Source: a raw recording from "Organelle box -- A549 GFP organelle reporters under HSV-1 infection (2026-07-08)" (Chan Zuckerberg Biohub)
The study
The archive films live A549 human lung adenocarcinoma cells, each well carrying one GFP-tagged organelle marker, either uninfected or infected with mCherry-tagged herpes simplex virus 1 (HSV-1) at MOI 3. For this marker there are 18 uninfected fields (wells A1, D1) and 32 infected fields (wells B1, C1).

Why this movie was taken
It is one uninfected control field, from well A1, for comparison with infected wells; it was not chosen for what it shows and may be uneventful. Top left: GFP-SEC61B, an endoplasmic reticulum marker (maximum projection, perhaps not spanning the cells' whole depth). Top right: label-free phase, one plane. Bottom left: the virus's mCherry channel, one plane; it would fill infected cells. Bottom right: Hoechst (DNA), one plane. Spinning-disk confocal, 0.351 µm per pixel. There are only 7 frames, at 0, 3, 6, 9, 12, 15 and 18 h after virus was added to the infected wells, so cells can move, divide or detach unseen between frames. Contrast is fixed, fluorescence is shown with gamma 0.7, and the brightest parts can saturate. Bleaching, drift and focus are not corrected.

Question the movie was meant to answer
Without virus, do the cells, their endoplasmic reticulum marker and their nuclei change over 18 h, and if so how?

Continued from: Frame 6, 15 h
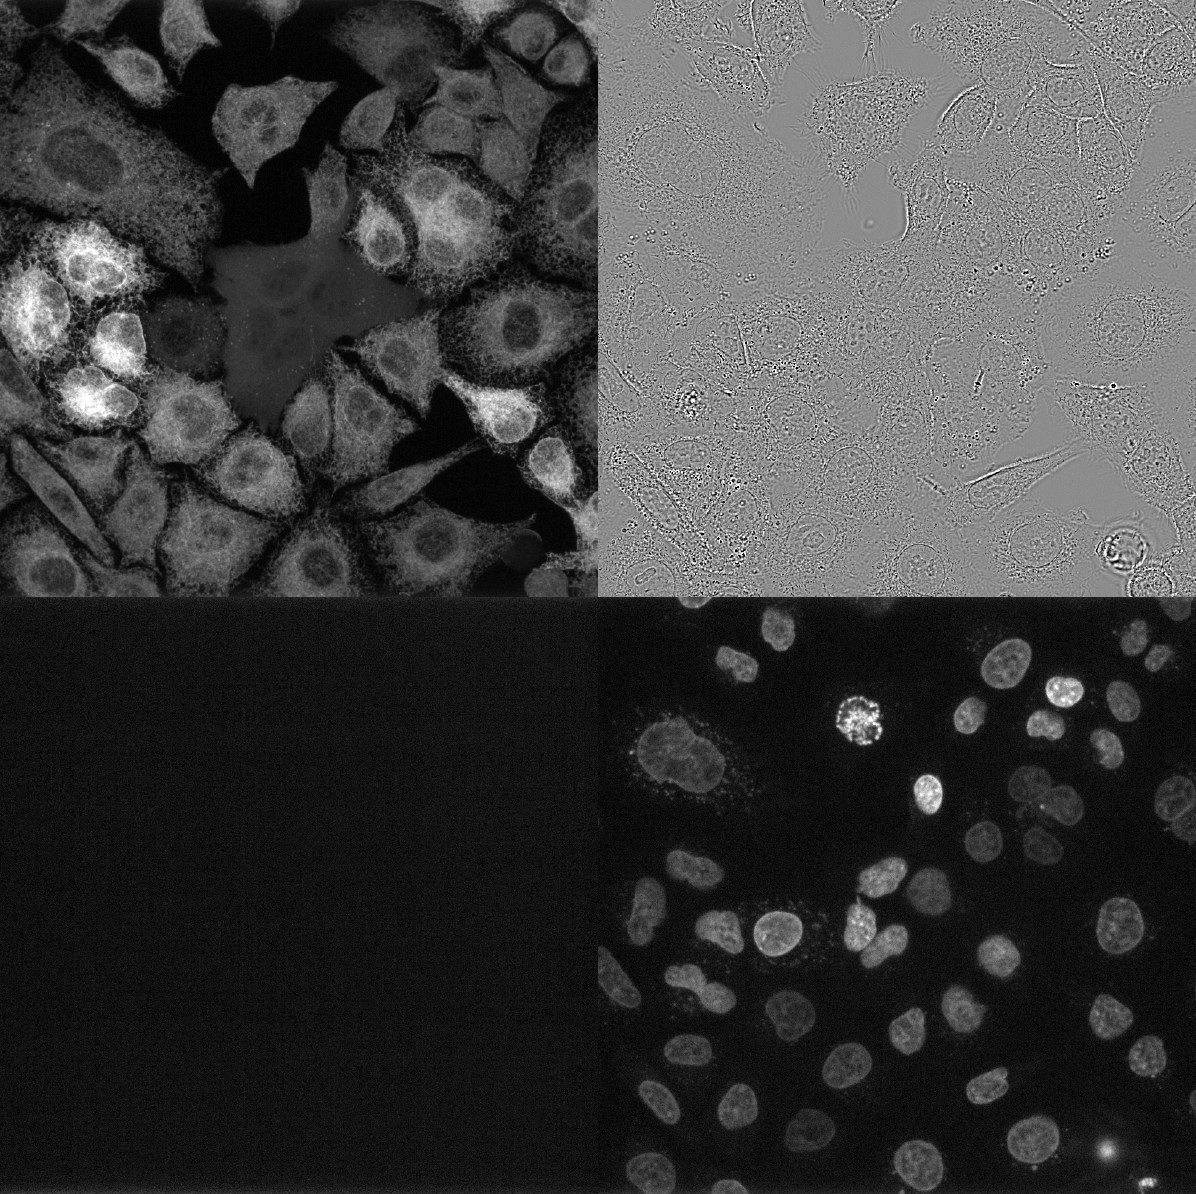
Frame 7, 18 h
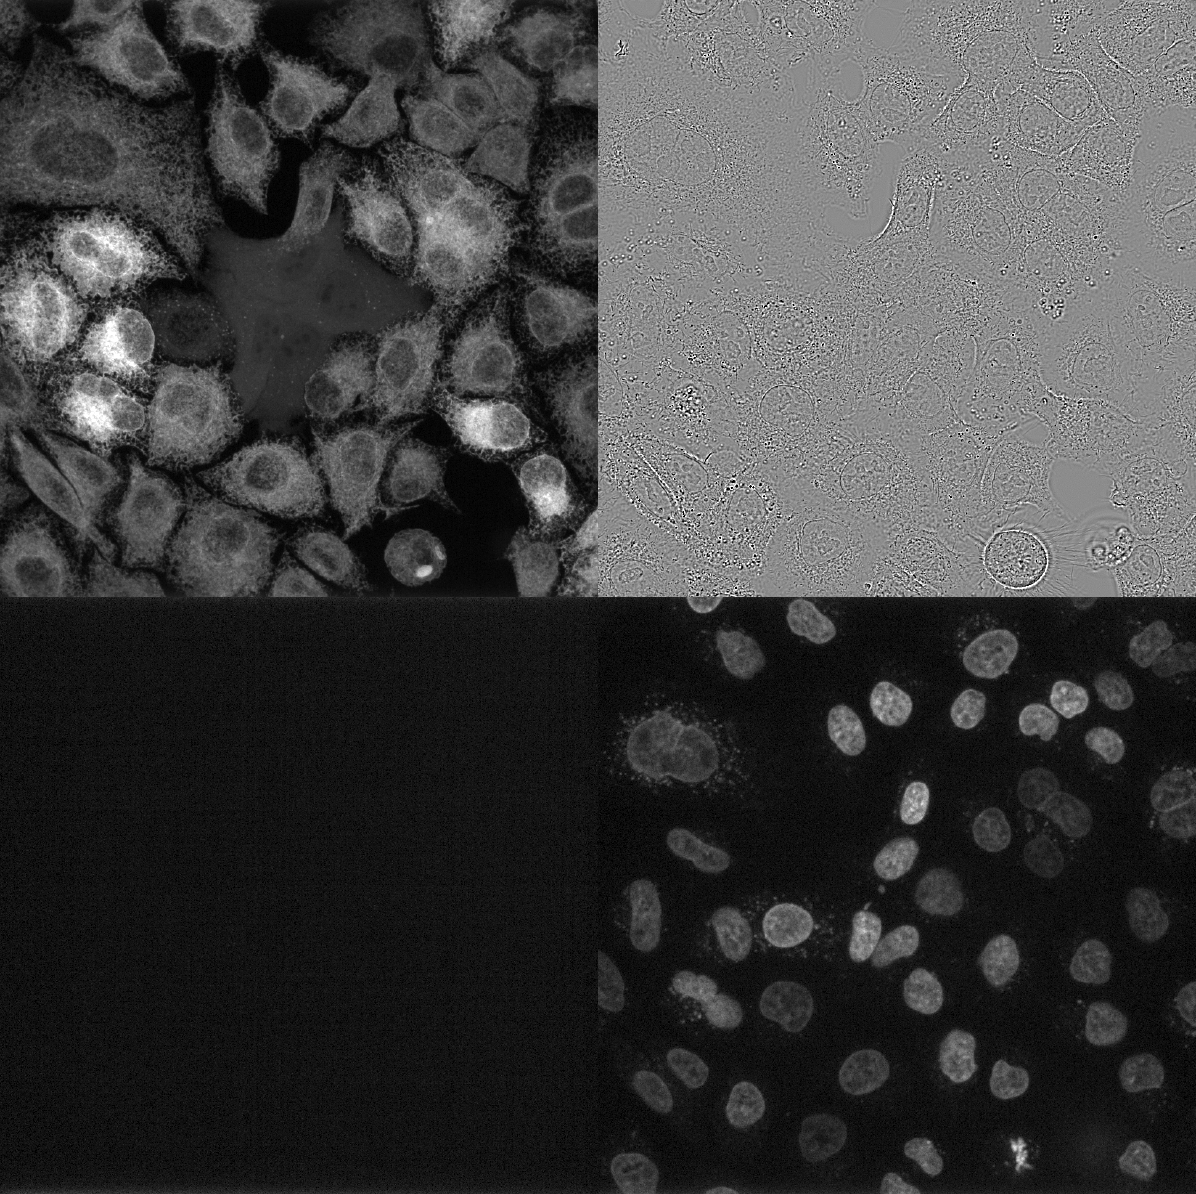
The cells keep dividing without virus, and one is now in mitosis. Near the lower right, a formerly spread cell has rounded up on radiating retraction fibres, its chromatin condensed into a ragged narrow mass, probably prometaphase or metaphase. Its SEC61B signal is mostly diffuse with two dense clumps, like the rounded cell at 0 h that went on to divide, so such clumps need not mean death. Mitotic ER is generally cleared from chromosomes, which could pack membrane this way.

The star-shaped cell has become two cells with interphase nuclei, supporting the prophase reading. Where the cell at the lower edge was in mitosis, a small interphase cell has re-spread; its sister is not identified. The broad cell at the right and another at the lower edge very probably divided too.

In the faint-marker area, the linked nuclei have moved apart: one keeps a Hoechst-stained stub, and a separate small body lies between them, probably a micronucleus left by a broken chromatin bridge, a known outcome of bridge severing (PMC8160109). The three-nucleus cell stays spread with reticular ER, so it has survived failed cleavage for at least 3 h. The dying body's DNA is out of focus again.

Across 18 h, mCherry stays empty and interphase ER remains reticular around mostly intact nuclei. The main changes are more, smaller cells, migration, and occasional death or abnormal division: the baseline for infected wells.

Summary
In these uninfected A549 cells, the ER marked by GFP-SEC61B spreads from the nuclear envelope as a lacy network. It is reorganised when a cell rounds up for mitosis, then re-forms around the daughter nuclei. A rounded cell with compacted chromatin at 0 h had become two spread cells by 3 h. Further probable divisions, inferred mostly from single cells becoming pairs, followed by 6 and 9 h and were most frequent between 9 and 15 h. Two cells were in mitosis at 15 h: one condensing its chromatin was two cells by 18 h, and a rounded one at the lower edge had re-spread. Another was in mitosis at 18 h. Nuclear profiles in the field rose from about 30 to over 50, mainly through division, although migration across the edges contributes. Marker-bearing cells covered about 42% of the field at 0 h and 87% at 18 h, and became smaller and more crowded. One cell, first seen at 6 h with a pyknotic nucleus, was probably apoptotic. A binucleate cell divided abnormally between 9 and 12 h, probably leaving a three-nucleus cell beside a mononucleate one. A faint-marker cell divided between 12 and 15 h, probably with a chromatin bridge, and a micronucleus-like body lay between its daughter nuclei at 18 h.

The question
Yes, the cells change: they divide, migrate and crowd together (compare 0, 9 and 18 h). Their interphase ER keeps its reticular, perinuclear organisation, and brightness differences between cells persist through division. The visible ER reorganisation accompanies mitosis (0, 15 and 18 h). Interphase nuclei mostly stay intact but become more numerous and often smaller. Hoechst dims throughout, including about fourfold in a giant nucleus that never visibly divides, so dilution by division cannot be the only cause; bleaching, dye loss or focus must contribute. mCherry stays empty throughout; in an infected field it first rose clearly at 9 h, so emptiness is informative mainly from then on. The movie answers clearly for proliferation and broad ER architecture, but only partly for ER amount, fine dynamics and death rate: the interval is 3 h, the marker is a projection, and this is one field.

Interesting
First, the giant cell at the left, with a bilobed nucleus, never visibly divides and has Hoechst-channel puncta, as does a non-dividing neighbour of the bright cluster. The puncta are present from the first frames, vary with focus rather than rising steadily, and occur in other cells and in uninfected well D, so they are not specific to these two. They could be dye-loaded or autofluorescent lysosomes. Polyploidy or senescence in the giant cell is a guess. LysoTracker, unstained controls, EdU and β-galactosidase staining would test it.

Second, two divisions look faulty. One suggests extra centrosomes, a multipolar spindle and incomplete cleavage; the other a chromatin bridge that broke to leave a micronucleus. I am fairly confident of the outcomes but not the mechanisms. Imaging every few minutes with tubulin, centrosome and histone markers, plus a membrane label, would show them.

Third, the rounded mitotic cells at 0 and 18 h contain dense SEC61B clumps, as does one in another uninfected field of this well, but the visible part of the rounded cell at 15 h does not. These could be mitotic ER packed away from chromosomes, or an effect of marker overexpression. The clumps are evident but their cause is uncertain. Z-stacks, endogenous ER staining and electron microscopy could distinguish these.

